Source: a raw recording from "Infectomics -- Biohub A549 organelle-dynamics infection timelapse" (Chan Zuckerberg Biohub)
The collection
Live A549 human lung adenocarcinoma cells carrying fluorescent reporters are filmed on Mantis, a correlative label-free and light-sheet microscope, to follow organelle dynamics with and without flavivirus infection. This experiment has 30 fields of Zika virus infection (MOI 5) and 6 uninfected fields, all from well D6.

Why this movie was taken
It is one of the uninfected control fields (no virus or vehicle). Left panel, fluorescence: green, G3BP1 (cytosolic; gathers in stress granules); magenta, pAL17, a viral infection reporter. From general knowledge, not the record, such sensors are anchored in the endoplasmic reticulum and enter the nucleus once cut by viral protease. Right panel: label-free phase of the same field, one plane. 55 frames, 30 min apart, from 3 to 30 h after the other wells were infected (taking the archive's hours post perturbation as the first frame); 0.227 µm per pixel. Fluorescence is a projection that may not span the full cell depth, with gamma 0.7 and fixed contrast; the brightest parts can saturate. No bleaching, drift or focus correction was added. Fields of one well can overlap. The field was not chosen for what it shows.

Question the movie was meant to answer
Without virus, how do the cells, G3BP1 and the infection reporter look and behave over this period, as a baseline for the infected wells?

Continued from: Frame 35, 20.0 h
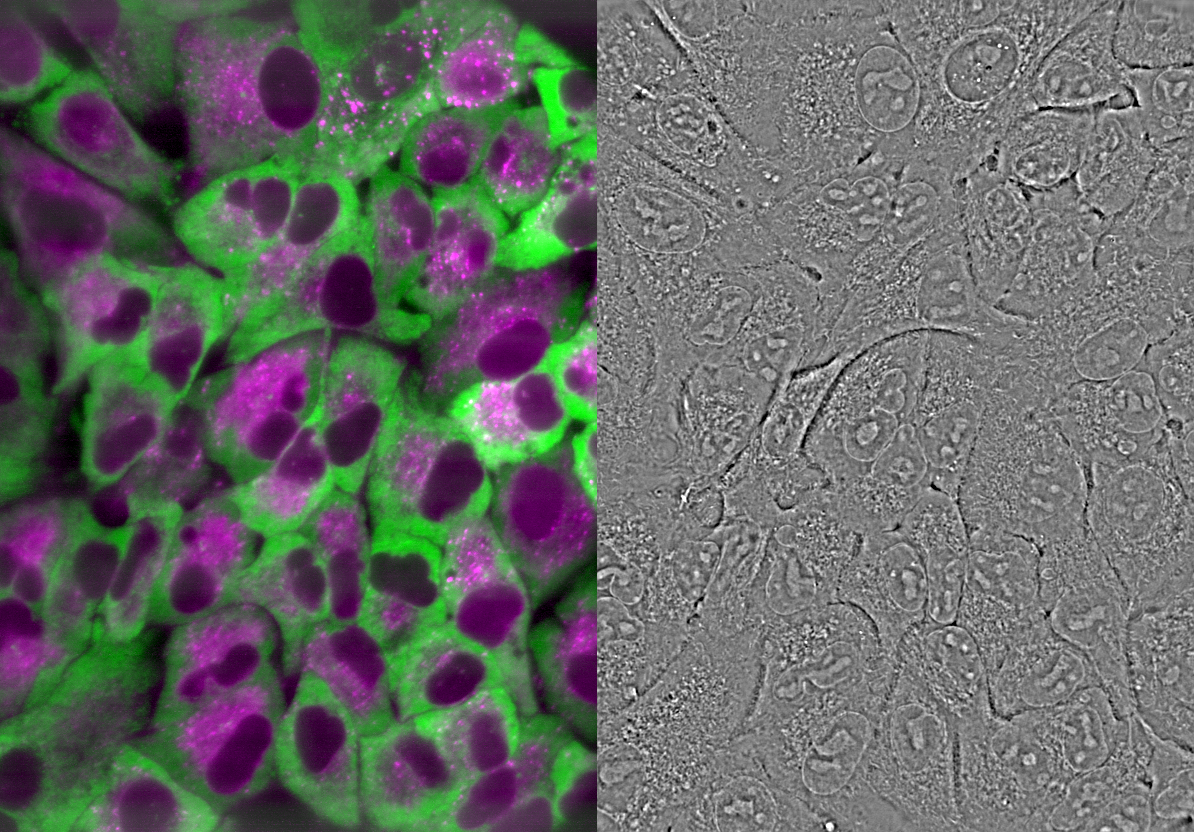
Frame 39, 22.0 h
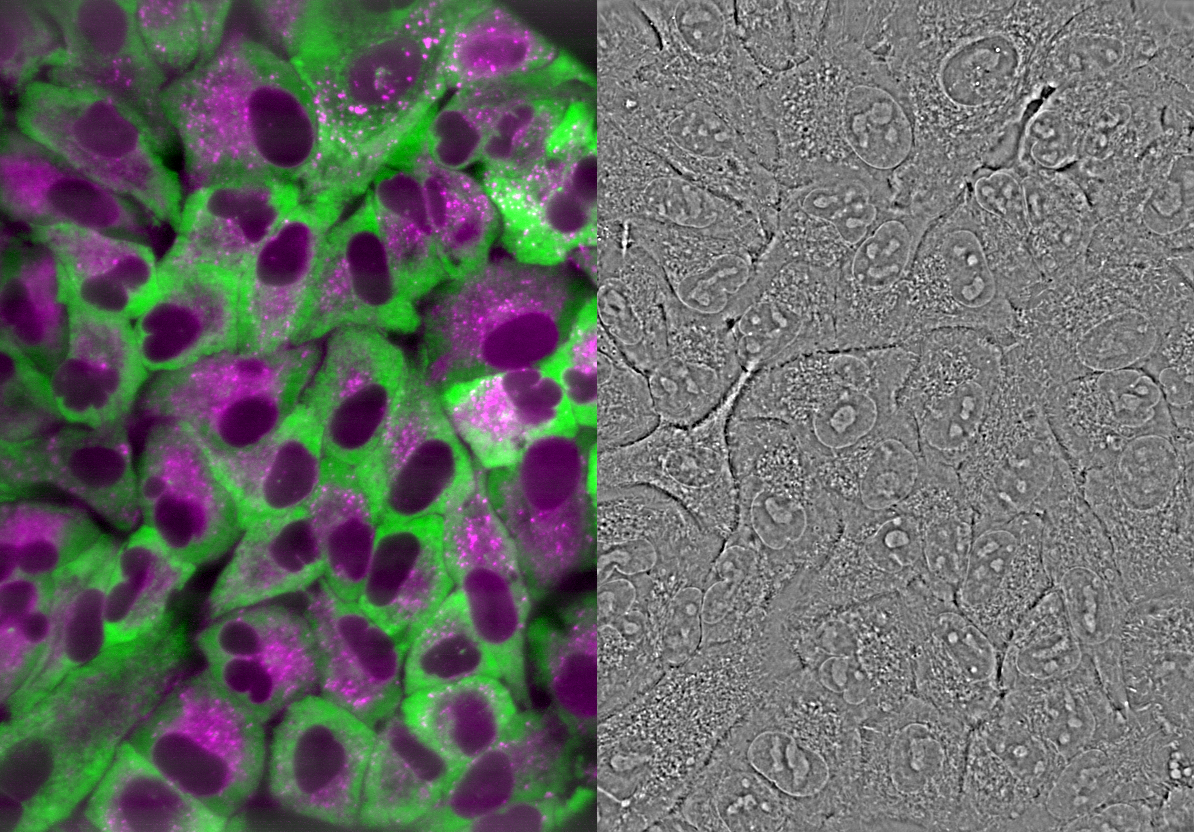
Division slows to one clear event. The large, low-G3BP1 cell at the left margin is still spread at 20.5 h, rounds with a bar in phase at 21.0 h, probably its metaphase plate, and is two daughters by 21.5 h. Its pAL17 spreads through the mitotic cell, then collects beside the daughters' re-forming nuclei.

The narrow, puncta-bearing cell that earlier crossed the gap keeps migrating instead of dividing. It slips beneath the cell whose nucleus becomes deeply scalloped, trailing a long thin process that has let go of the cells above by 21.5 h, and settles by 22.0 h as a triangle whose concave edges suggest tension between attachments. The scalloped cell does not round, so its nuclear shape probably reflects crowding or cytoskeletal force.

The hazy nuclei among the upper-right daughters darken again by 22.0 h, supporting thick cytoplasm or incomplete import recovery rather than cleavage. In the pAL17-rich cell, the small nuclear body moves away from the main nucleus across the pAL17 pool, so a separate small nucleus or micronucleus now fits better than a lobe.

The bright spotted cell at the right margin carries pAL17 puncta in near-saturated G3BP1, so its spots cannot be called stress granules; elsewhere G3BP1 stays diffuse.

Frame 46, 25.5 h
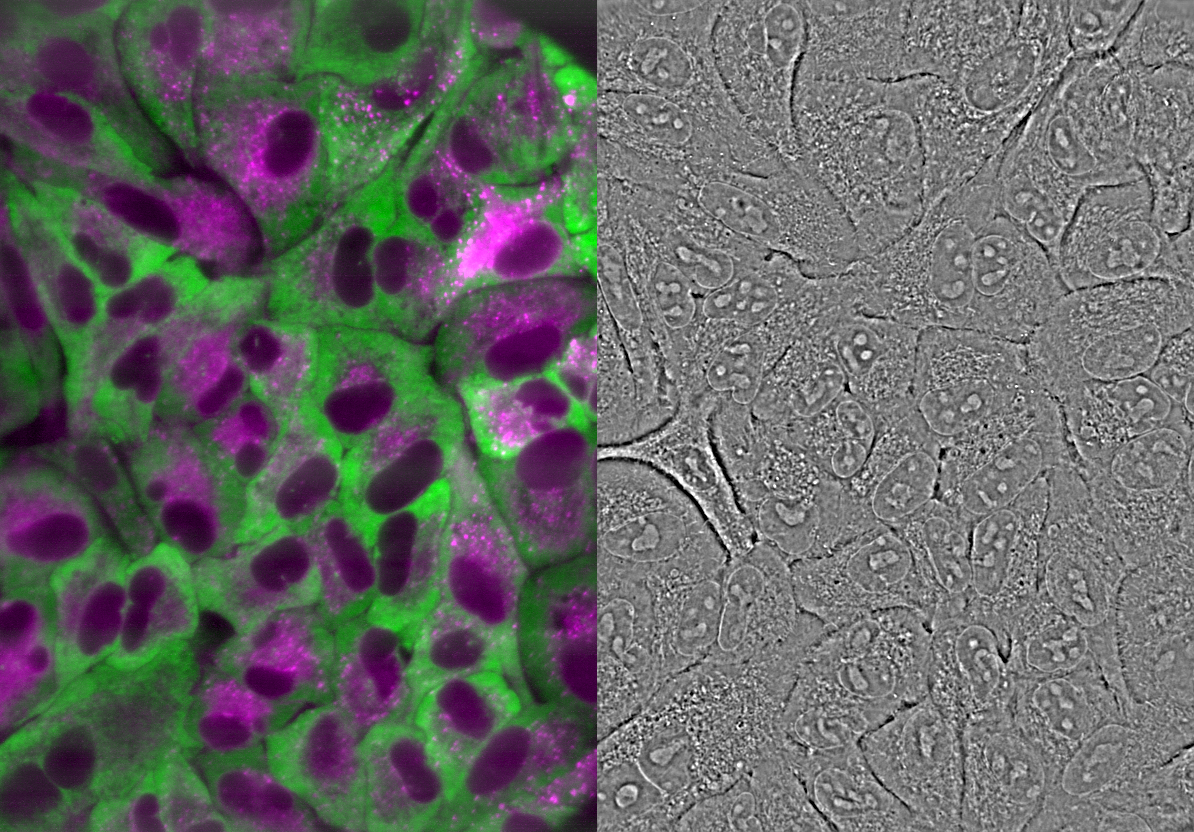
Division picks up again without stress. The pAL17-rich cell in the middle of the sheet, followed since it was born from the 10.0 h division, is spread at 23.0 h, round at 23.5 h, two phase-bright daughters at 24.0 h and flattening at 24.5 h. Its cycle of about 14 h is shorter than the roughly 24 h population doubling reported for untreated A549 cells (PMC7781920), so its small separate nuclear body did not hold it back. By 25.5 h one daughter has a small round nuclear profile beside its main one, so nuclear irregularity may recur through division, though lobing remains possible. A second cell, near the lower edge, is round with chromosome-like bars at 24.0 h and has two small re-forming nuclei by 24.5 h; a third, mostly out of view below it, rounds and appears as two small bodies over the same hour.

A very pAL17-bright cell crawls in from the right by 24.0 h and spreads where the G3BP1-rich spotted cell had been. Its nucleus stays much darker than its near-saturated cytoplasm, so high expression alone does not mimic cleavage. On the upper left, another cell sends a broad lobe into a gap with its pAL17 pool leading. The concave triangular cell stays taut, and G3BP1 forms no clear granules.

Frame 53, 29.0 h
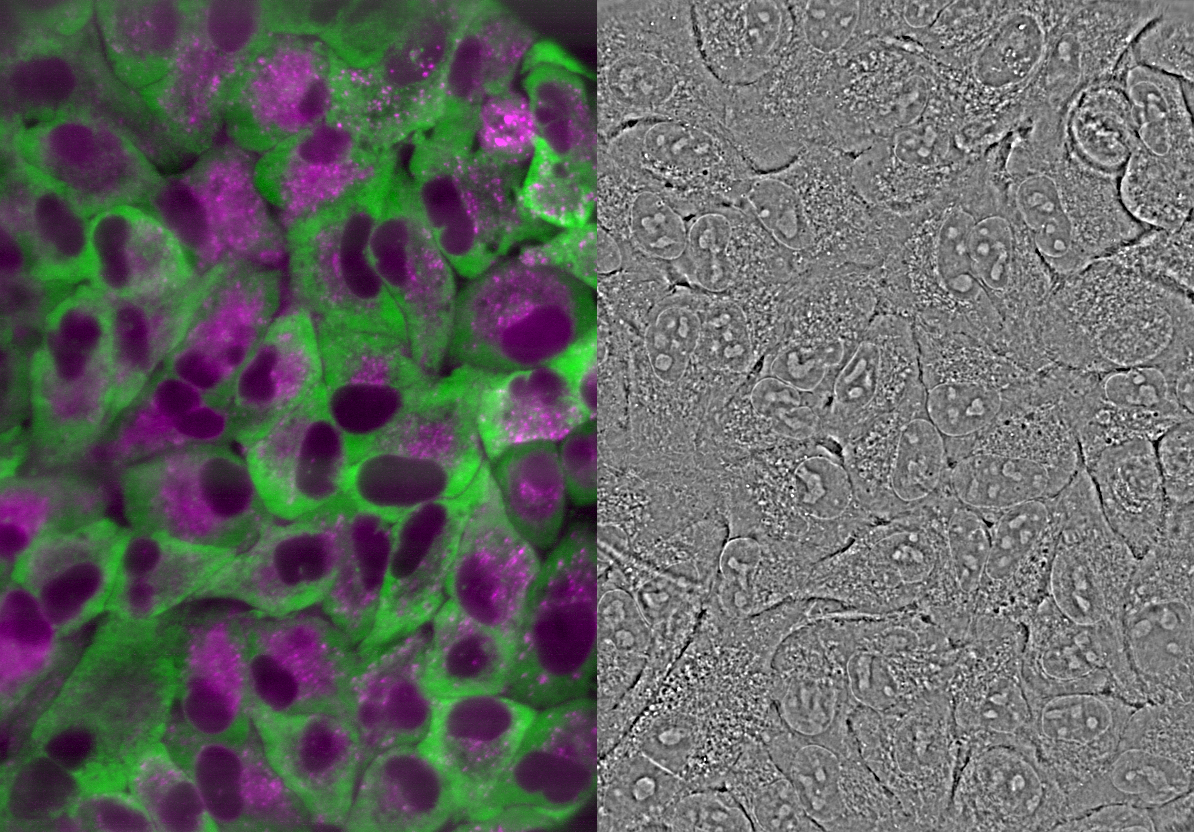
The sheet, now nearly closed, keeps dividing without stress. A pAL17-rich cell in its upper part goes from spread at 25.5 h to spherical at 26.0 h, with puncta ringing a bar-like zone, probably the metaphase plate, and is two daughters by 26.5 h. One daughter's notched nucleus smooths by 29.0 h. On the right, a large-nucleus cell has already pulled in its edges and lost its clean nuclear outline at 28.0 h, rounds fully around its own dark bar at 28.5 h and is probably a pair by 29.0 h.

The very pAL17-bright cell loses its dark nucleus between 28.0 and 28.5 h, then becomes a compact phase-bright sphere with mottled, dimmer pAL17. Mitotic entry with envelope breakdown is likely and could briefly mimic cleavage, though death is not excluded.

The taut triangular cell no longer stands out by 28.0 h; spreading neighbours occupy its gap, and only thin strands remain nearby. The small nuclear profile noted at 25.5 h now looks more like a lobe, since phase outlines one elongated nucleus. G3BP1 forms no clear granules, and interphase nuclei still exclude most pAL17.

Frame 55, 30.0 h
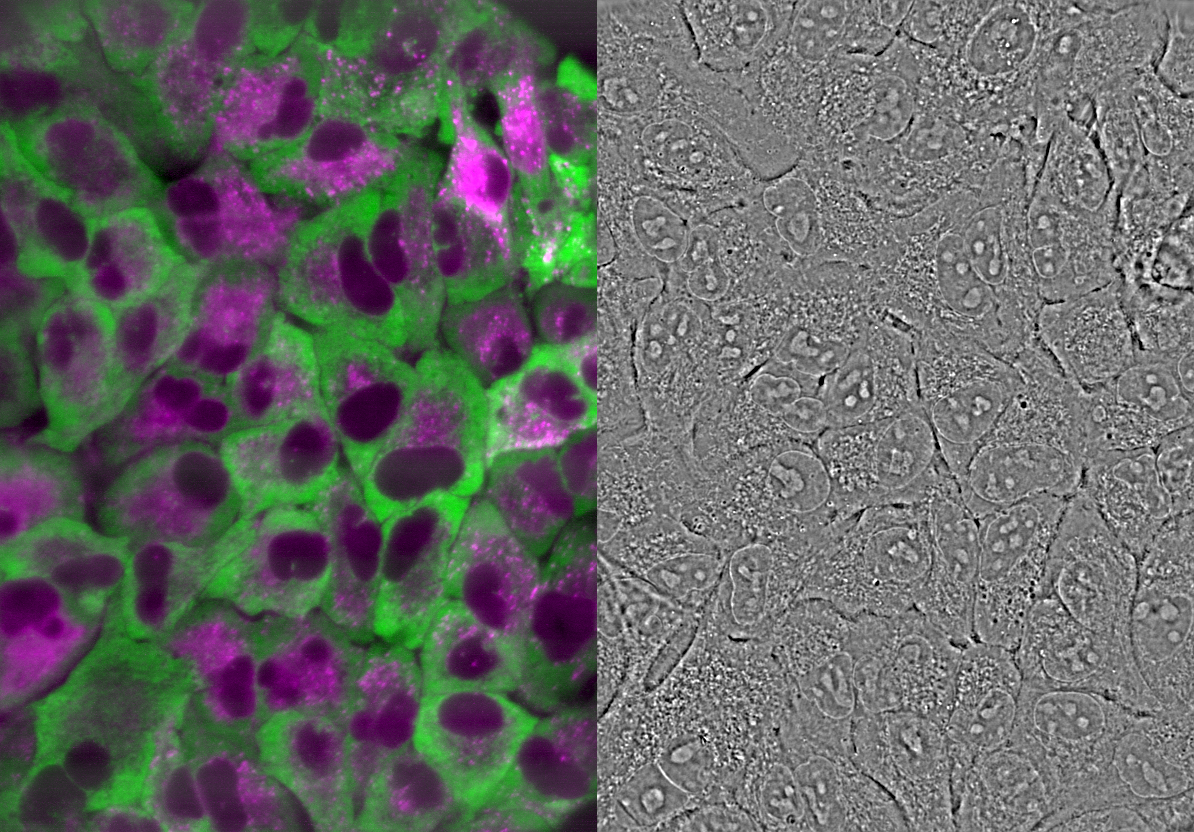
The very pAL17-bright sphere was dividing, so death can be dropped for that cell. Phase shows two rounded bodies by 29.5 h, and by 30.0 h two elongated pAL17-bright daughters have spread. One already has a nucleus much darker than its cytoplasm; the other's is still hard to resolve, probably beneath dense reporter. Loss of nuclear contrast here reflected mitosis rather than cleavage.

Below them, a large-nucleus cell, still interphase-like at 29.0 h, gathers puncta around an irregular dark zone at 29.5 h, probably its chromosomes, and is two small-nucleus cells by 30.0 h. The pair suspected at 29.0 h keeps flattening.

The G3BP1-rich spotted cell turns blotchy and rugged in phase, with bright G3BP1-pAL17 patches and dark vacuole-like spots. Crowding-driven retraction or early damage could explain this. Only its brightest patches saturate, but they are the ones that would have to be resolved, so stress granules stay undecided there. Elsewhere G3BP1 stays diffuse, so the uninfected baseline ends as a proliferating, crowded sheet with no sustained nuclear pAL17 gain.

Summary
Without virus, these A549 cells close a gap by migrating, then fill the sheet by dividing, as G3BP1 stays dispersed in the cytosol and pAL17 stays mostly outside interphase nuclei. From 3 to 8.5 h, edge cells crawl, bridge the gap and jump forward as their rears release, which fits actin-driven protrusion with actomyosin contraction. Their pAL17 pools often lead the nucleus. The main gap narrows sharply by 9.5 h, but smaller openings come and go. The slender cell that crosses it is not seen to divide: it threads through the sheet and by 22 h sits as a taut triangle near the opposite side.

One cell rounds by 9.5 h and is two daughters by 10.0 h. Divisions then cluster, especially around 14-20 h, slow near 22 h, and resume by 24 h; about two dozen are seen overall, plus a few cut off by the margins. Rounding cells lose their clean nuclear outline and pAL17 spreads through the cell centre, then daughters re-form small, folded nuclei that exclude it and enlarge. One daughter of the first division divides again about 14 h later. By 30 h the sheet is crowded, with smaller cells and no widespread damage, although one G3BP1-rich cell looks distressed.

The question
The movie answers clearly for this field that uninfected cells keep migrating and dividing without sustained nuclear pAL17 gain; compare 3.0, 14.0, 20.0 and 30.0 h. Sampled nuclei carry a median of 0.5-0.9 times the pAL17 of the cytoplasm around them throughout, with none above about 1.5, and a second uninfected field behaves alike. In one infected field measured the same way, the brightest tenth exceed 1.6 by 9 h and 4 by 19.5 h, so cleavage would have been visible. Mitosis is the main mimic: nuclear contrast disappears at 9.5 h and 28.5 h, then returns in daughters. High expression alone is not a mimic, since one very bright cell keeps a darker nucleus before dividing. Absolute pAL17 levels need care, because the signal steps down at 8.5 h and up at 17.5 h in infected and uninfected fields together, an instrument effect.

The G3BP1 answer is nearly as good. Compact G3BP1 spots stay at 6-15 per sampled frame here, while they rise from 7 to about 60 in that infected field by 20.5 h. Saturation still obscures spots in the brightest cells, projection may miss small granules, and 30-minute sampling could miss brief ones. Without a stress control, neither field shows whether those infected-cell spots are stress granules.

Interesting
1. Daughter nuclei are often lobed or multiple-looking (12.0, 14.0, 20.0 h), and such cells still divide: a deeply lobed one in two at 15.5 h, and one with a separate small nuclear body at 24.0 h. This could reflect uneven envelope re-formation, mis-segregation or crowding. Lobing is fairly certain; micronuclei are not. Histone and lamin reporters filmed in three dimensions every few minutes would separate these.

2. The arching cell flattens into a large plate and is not seen to divide. It keeps bright puncta and a nucleus with weak contrast against its cytoplasm, including a bright body near a nucleolus at 14.0 h. It may be senescent-like, autofluorescent or expressing the reporters abnormally. The pattern is clear, its cause speculative; unlabelled controls, lysosomal dyes, EdU and senescence staining would help.

3. pAL17 looks more like broad perinuclear patches at 30.0 h than the scattered puncta of 3.0 h. Its fine contrast relative to mean signal falls by about a third between 9 and 30 h, but falls as much in another uninfected field and in an infected one. Something shared, such as bleaching, haze or time in culture, is therefore more likely than crowding of this sheet alone. My confidence is moderate. Fixed-time imaging of unexposed fields, with ER, Golgi and lysosome markers, would test this.

